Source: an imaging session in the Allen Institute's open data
# A motor cortex neuron that bursts at the restart after a failure

A thirsty mouse had to bring a water spout to its mouth using one neuron in its motor cortex. Once the task became hard, that neuron showed a peculiar habit. After a rewarded trial it nearly always stayed quiet as the next one began. After a failed trial it burst around the restart about half the time, and often delivered the spout within three seconds, though it won no more often overall.

The neuron did not act alone. It belonged to a small group of cells that already fired together before the task began, and it joined mainly that group's stronger events. Around it, other cells divided each drink into a before, a during and an after, and five cells dimmed as the mouse licked. All of this comes from one session in one mouse.

## The circuit and the task

Layer 2/3 of motor cortex combines input from sensory cortex, frontal cortex and thalamus, and passes the result to the deeper cells that command movement. A brain–computer interface gives one of its neurons, the conditioned cell, a direct effect on the world. Earlier work with this task found that mice raise that cell's activity within tens of trials while most surrounding cells change little (Daie and colleagues, 2026, preprint).

Here, 30 hand-picked cells were imaged 150 micrometres deep in the primary motor cortex of a three-month-old male, for 103 seconds before the task and 23 minutes during it. The mouse came from a Cas9 line that marks no particular cell class, so the cells' types are unknown. So is the mouse's earlier experience of the task.

Each trial began with a tone and the spout 7 mm from its goal. The brighter the conditioned cell's calcium signal, the faster the spout advanced. If it arrived within 10 seconds, a lick released water. Three or more seconds later, whatever the outcome, the spout was pulled back and the next tone sounded. The mouse succeeded on 74 of 119 trials.

Activity is given as percentage brightening above a cell's own baseline, and changes in it as percentage points. A burst is a brightening of more than 25%.

## The conditioned cell joins the strong events of an existing group

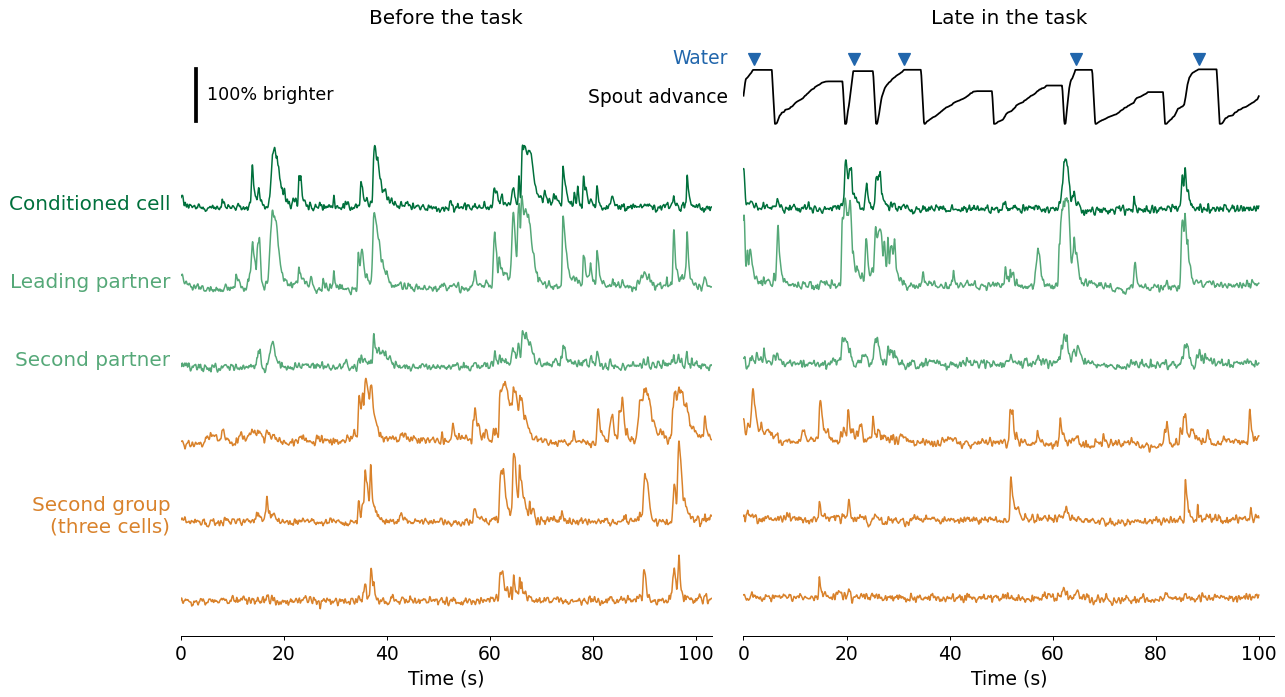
The conditioned cell burst 114 times during the task, typically for 1.1 seconds and to a peak of 54%. One other cell, its leading partner, was active in 111 of those bursts, where chance would give about 41%. The two had a correlation of 0.85 before the task and 0.78 during it. A second partner followed more loosely (0.77 and 0.51). The conditioned cell's correlation with a typical cell in the task was only 0.12.

The partnership was lopsided. The conditioned cell burst in 6 of the partner's 44 events of 25–50%, and in 74 of its 78 events above 100%. A dimmer copy of the partner would give similar counts, but the cell's share also grew steadily: it rose 7% as much as the partner in the weakest events and 43% as much in the strongest. The partner rose first in 52 of 67 large, isolated bursts, by a median of about 35 milliseconds, which need not mean it drove the other.

The two signals shared almost no frame-to-frame noise, so they were not two readings of the same patch of image. Their correlation stayed at 0.71 after allowing for the activity of cells outside the group, which argues against a common background glow. Two parts of one neuron cannot be strictly excluded without anatomy.

A second group of three cells kept a different schedule. Its members correlated with one another at 0.51–0.63 in the task, but with the conditioned cell at only 0.09–0.19. This group also predated the task. Indeed the whole pattern of which cells fired with which was much the same before and during it (correlation 0.82 across all pairs).

The simplest mechanism is a shared drive that varies in strength, with the conditioned cell needing more of it than its partner to brighten. Local excitatory connections could supply that drive, as could a common input tied to some movement. Either way, a reward nominally earned by one neuron followed the firing of a group.

## The group surged after a run of misses, but only to a level it already had

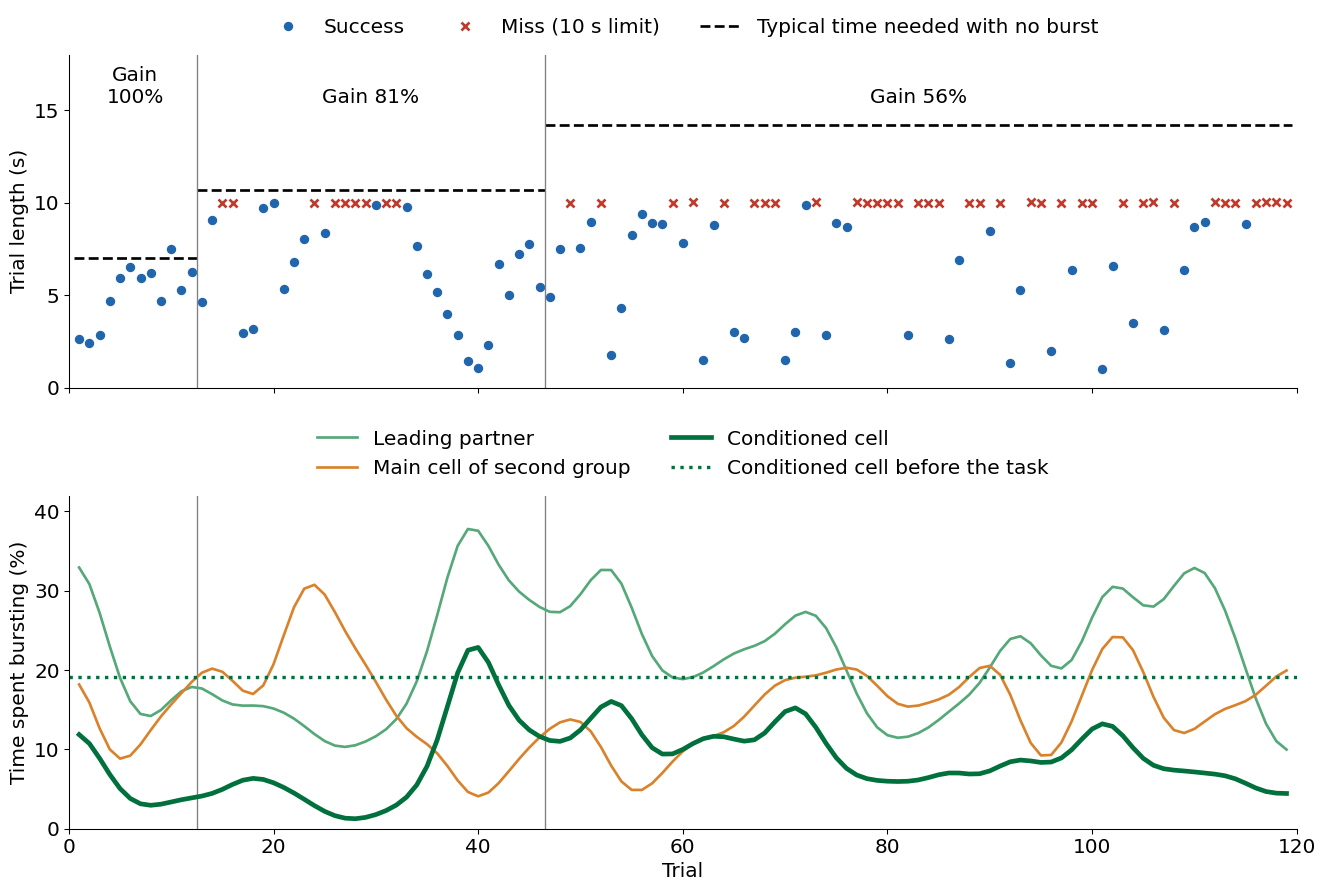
At first the task asked little of the cell. Between bursts, faint activity and measurement noise kept the spout creeping forward, enough to complete the trip in about 7 seconds. All of the first 12 trials succeeded. The experimenter then cut the gain, the spout speed per unit of brightness, at trial 13 and again at about trial 47. The cell also dimmed slightly between bursts, and creep alone now needed about 11 and then 14 seconds. At the final gain, all 37 successes contained a burst, and all 23 trials without one failed.

The cell did not respond to the first cut by firing more. In trials 24–33 it spent only 1.4% of the time bursting, and seven of those ten trials failed. The main cell of the second group, which had no hold on the spout, was bursting 22% of the time.

Then the balance reversed. From trial 33 to trial 40, every trial was shorter than the last, falling from 9.8 to 1.1 seconds. Across trials 34–46 the conditioned cell burst 16% of the time, the second group's main cell fell to 8%, and every trial succeeded. At the final gain the conditioned cell settled to 9%, and success fell to 37 of 73.

The increase was shared with the partner. Comparing the first 33 trials with all later ones, and allowing for drifting baselines, mean activity rose by 48% in the conditioned cell and 50% in its leading partner. The median change in the other cells was zero.

This resembles learning, but two results urge caution. The conditioned cell's activity wandered enough that such a step could arise by chance somewhere in the session (probability 0.1–0.2). And before the task, with no reward at stake, it was already bursting 19% of the time, or 15% allowing for a slightly brighter baseline. Its largest burst came then too: 130%, against 116% in the task. That short sample may flatter a cell chosen for being active, but it shows that the task required no new level of activity.

Monkeys adapt to an interface most readily when it asks for patterns their cortex already produces (Sadtler and colleagues, 2014). If this mouse learned, it probably learned to call up an existing group event more often. A change in arousal could look the same.

## Late in the session, a burst often meets the restart after a miss

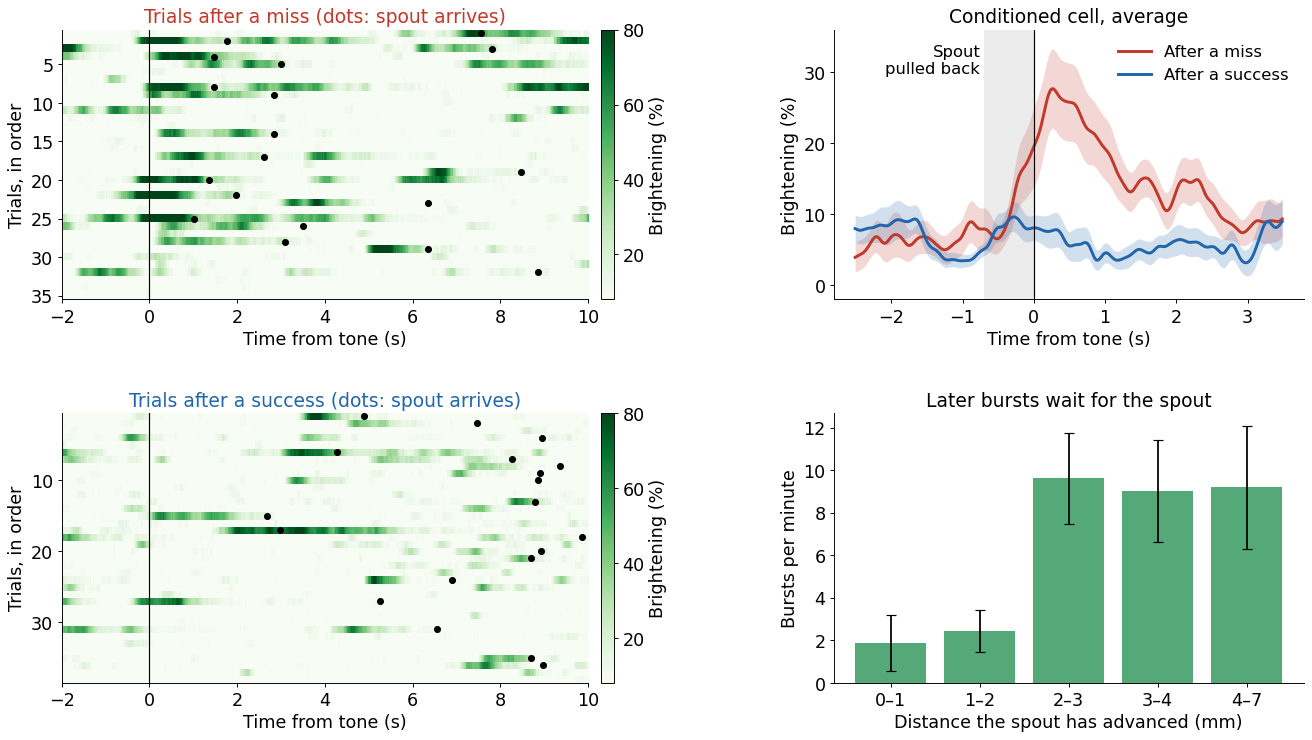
The left and upper right panels show the 73 trials at the final gain. After a miss, the conditioned cell was bursting within 1.5 seconds of the tone on 17 of 35 trials. After a success, it did so on 3 of 38 (probability about 0.0001, for a comparison chosen afterwards). Successful trials took a median of 2.9 seconds when they followed a miss and 8.7 seconds when they followed a success. Of the 14 trials won in under 4 seconds, 12 came after a miss.

The trigger seems to have been the whole restart, since most of these bursts began before the tone. When time ran out and the spout simply stopped, no cell responded clearly. Three seconds later, six of the 17 bursts began while the spout was being pulled back. Six more began about 0.1 seconds after the tone, which sounded as the spout came to rest, so either could have been their stimulus. Four were already under way before the pullback, and one came later.

Almost no licks accompanied the start of these trials, and the brain moved only about a micrometre. The rules offer another dull explanation: after a success, but not after a miss, the rig waited for the cell to be quiet before restarting. Yet among trials in which the cell was quiet anyway, early bursts followed 12 of 28 misses and 1 of 31 successes.

Recovery from the previous burst may contribute, because a miss usually meant a longer silence. Among trials in which the last burst had ended within seven seconds, the difference persisted, though on few events (5 of 14 against 3 of 36). The habit was also absent before the final gain, when early bursts followed none of nine misses and 7 of 36 successes.

Nor was it confined to one group. At the final gain, the second group's main cell was bursting early after 22 of 35 misses and 9 of 38 successes. It was already brighter before the pullback, at 14% against 4%.

A plausible guess is that an unrewarded mouse stays alert and poised to move, so that the retreating spout or the tone tips both groups over threshold. A mouse that has just drunk may be briefly settled. On this view the memory of the last outcome lies in the animal's state, perhaps carried by neuromodulators, and need not be stored in these cells. Pupil size and body movement were not available to test it.

## Later bursts tend to wait for the spout to come closer

When the cell let the start pass, it tended to stay quiet until the creeping spout had covered about 2 mm (lower right panel above). Across the session, first bursts arose at 2.2 per minute before that point and 9.3 per minute beyond it.

Distance and elapsed time are entangled, but the creep varied enough to separate them in part. Between 2.5 and 5.5 seconds after the tone, the rate was 2.4 per minute with the spout still far and 11.5 with it nearer. The 2 mm boundary was picked from these same data, so the result is suggestive.

In the published version of the task, a pole on the spout lets the whiskers sense its approach. If something similar happened here, touch could close a positive feedback loop: the approaching spout excites the group, and the group pulls the spout closer.

Neither kind of timing made the cell a better controller overall. Success was equally likely after a miss (18 of 35) and after a success (19 of 38). At the final gain the cell burst about as much between trials as within them, 11% against 9% of the time. Its output would have won 48% of arbitrarily placed trials, against 51% of the real ones. Bursts were tied to events in the task, but too many still fell when they could earn nothing.

## The second group brightens ahead of licking, whether or not water follows

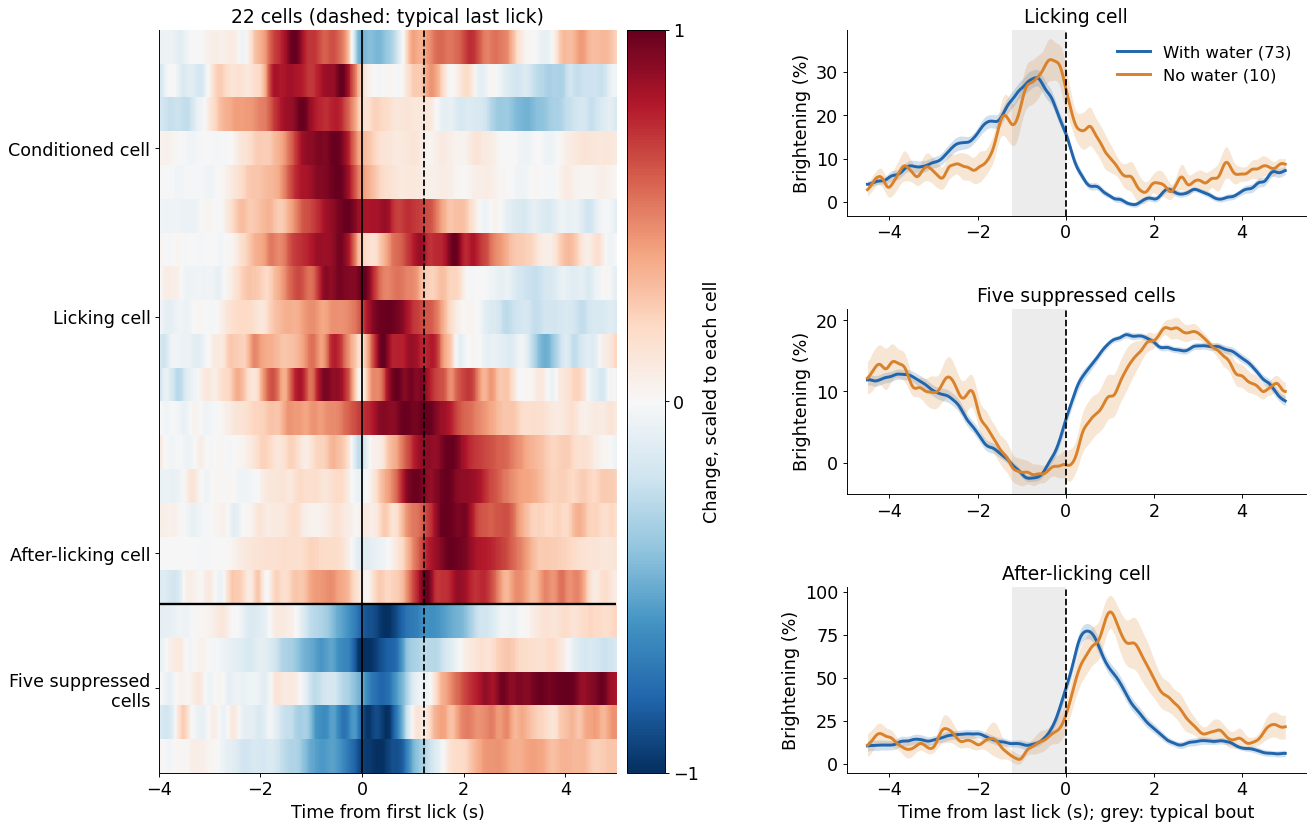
The mouse drank in short bouts of about nine licks, lasting 1.2 seconds. Around these bouts, 17 of the 30 cells brightened reliably by more than five points. Eight peaked before the first lick, four during licking (one appears at upper right) and five after it. The order held when one half of the bouts was compared with the other (rank correlation 0.80).

The second group's main cell was among the earliest. On average it was halfway to its peak 2.3 seconds before the first lick, ahead of the conditioned cell at 1.5 seconds. The conditioned cell must fire before most rewarded licks, because it brings the spout. But there were also ten dry bouts, when the spout came within reach on a failed trial and the mouse licked for nothing.

In the second or so before those bouts, the conditioned cell was brightened by only 9%, against 34% before rewarded ones. That gap is built in, since a quiet cell makes a miss, but it shows that licking needed no burst. The second group's main cell was about equally bright before both, at 28% and 25%. During misses it averaged 9% until the spout had covered 4 mm, and 33% beyond 5 mm. The group's other two cells rose more weakly.

So this patch of cortex was not idle during failures. The second group may reflect expectation, a preparatory movement or the feel of the nearing spout.

## Five cells dim during drinking and then overshoot

Five cells behaved in the opposite way. They fluctuated continuously around a raised level, as steadily firing neurons do, and dimmed by 5–18 points during licking. Their average fell in 71 of 73 rewarded bouts and in all ten dry ones. The decline began about 1.3 seconds before the tongue first touched the spout. After the last lick they overshot their earlier level by about seven points and settled some four seconds later, as the next trial began.

Dimming is what movement artefacts look like, and licking did shift the brain, by about 6 micrometres sideways and roughly 2 in depth. The rig followed sideways shifts only once a second, and re-centring could change a cell's brightness by as much as 17 points. The thin pale stripe at the first lick in the figure probably comes from this lag.

The suppression, however, was just as deep immediately after re-centring, at about 13 points. With the brain equally displaced, the five cells averaged 0% during licking and 16% just after it. Nearly silent cells did not dim at all; they brightened by two or three points. Movement may distort the size of the effect, but it is unlikely to be the cause.

These cells probably receive inhibition, or lose a steady excitatory input, as the mouse prepares to lick. They might maintain a waiting posture that drinking interrupts. Their sustained activity would also suit inhibitory interneurons, whose pause could release the cells that fire during licking. Both ideas are guesses.

## A cell fires most strongly after licking, even without water

One of the largest responses came when the drinking was over. The after-licking cell stayed nearly flat as the bout began, then rose to a median peak of 103% about half a second after the last lick. It exceeded 40% in 64 of 73 bouts, and its peak came later when bouts were longer. With the brain equally displaced, it stood at 20% during licking and 75% afterwards.

Its timing, 1.3 seconds after the water, makes it look like a reward signal. But it responded just as strongly after dry bouts, with a median peak of 106%. Only the timing differed: without water the peak came 1.0 second after the last lick instead of 0.5. The five suppressed cells were likewise slower, regaining their earlier level 1.3 seconds after a dry bout and 0.3 seconds after a rewarded one.

Against a strict stop signal, the peak in rewarded bouts was tied no more tightly to the last lick than to the water. And nearly half of the cell's events above 40% came at other times, though these were smaller, typically 67%. The cell may follow a movement, such as settling the jaw or paws, which comes promptly after a drink and late when the mouse is still searching. Cerebellar Purkinje cells are known to change their firing before lick bouts end, and perturbing them can end a bout (Gaffield, Sauerbrei and Christie, 2022). Such a signal could reach motor cortex through the thalamus, although this session cannot trace it.

## A nearly silent cell wakes for something rare

One cell ignored ordinary drinks and was nearly silent for most of the session. Twice, almost nine minutes apart, it brightened for about seven seconds, each time by 56%. These episodes coincided with the only two occasions on which the spout registered contact while still more than 2 mm from its goal, well short of where drinking normally began. Briefer bursts, without contact, recurred for half a minute after the first. Another cell gave its largest responses during the same two episodes.

The contacts may have come from the paws, during grooming or a grab at the spout. Two events prove little. They do suggest that a cell which looks unresponsive in a task can take part in an action the task rarely calls for.

## What the session suggests

The interface was attached to a circuit that already had its own groups, and whose cells followed waiting, licking and stopping. Nothing here shows that the mouse isolated a single neuron. The conditioned cell fired when its group was strongly active. The odds of that probably depended on the nearness of the spout and, late in the session, on the last outcome. Whether the group's events correspond to a covert movement, and whether practice would confine them to the moments when they pay, remain open.

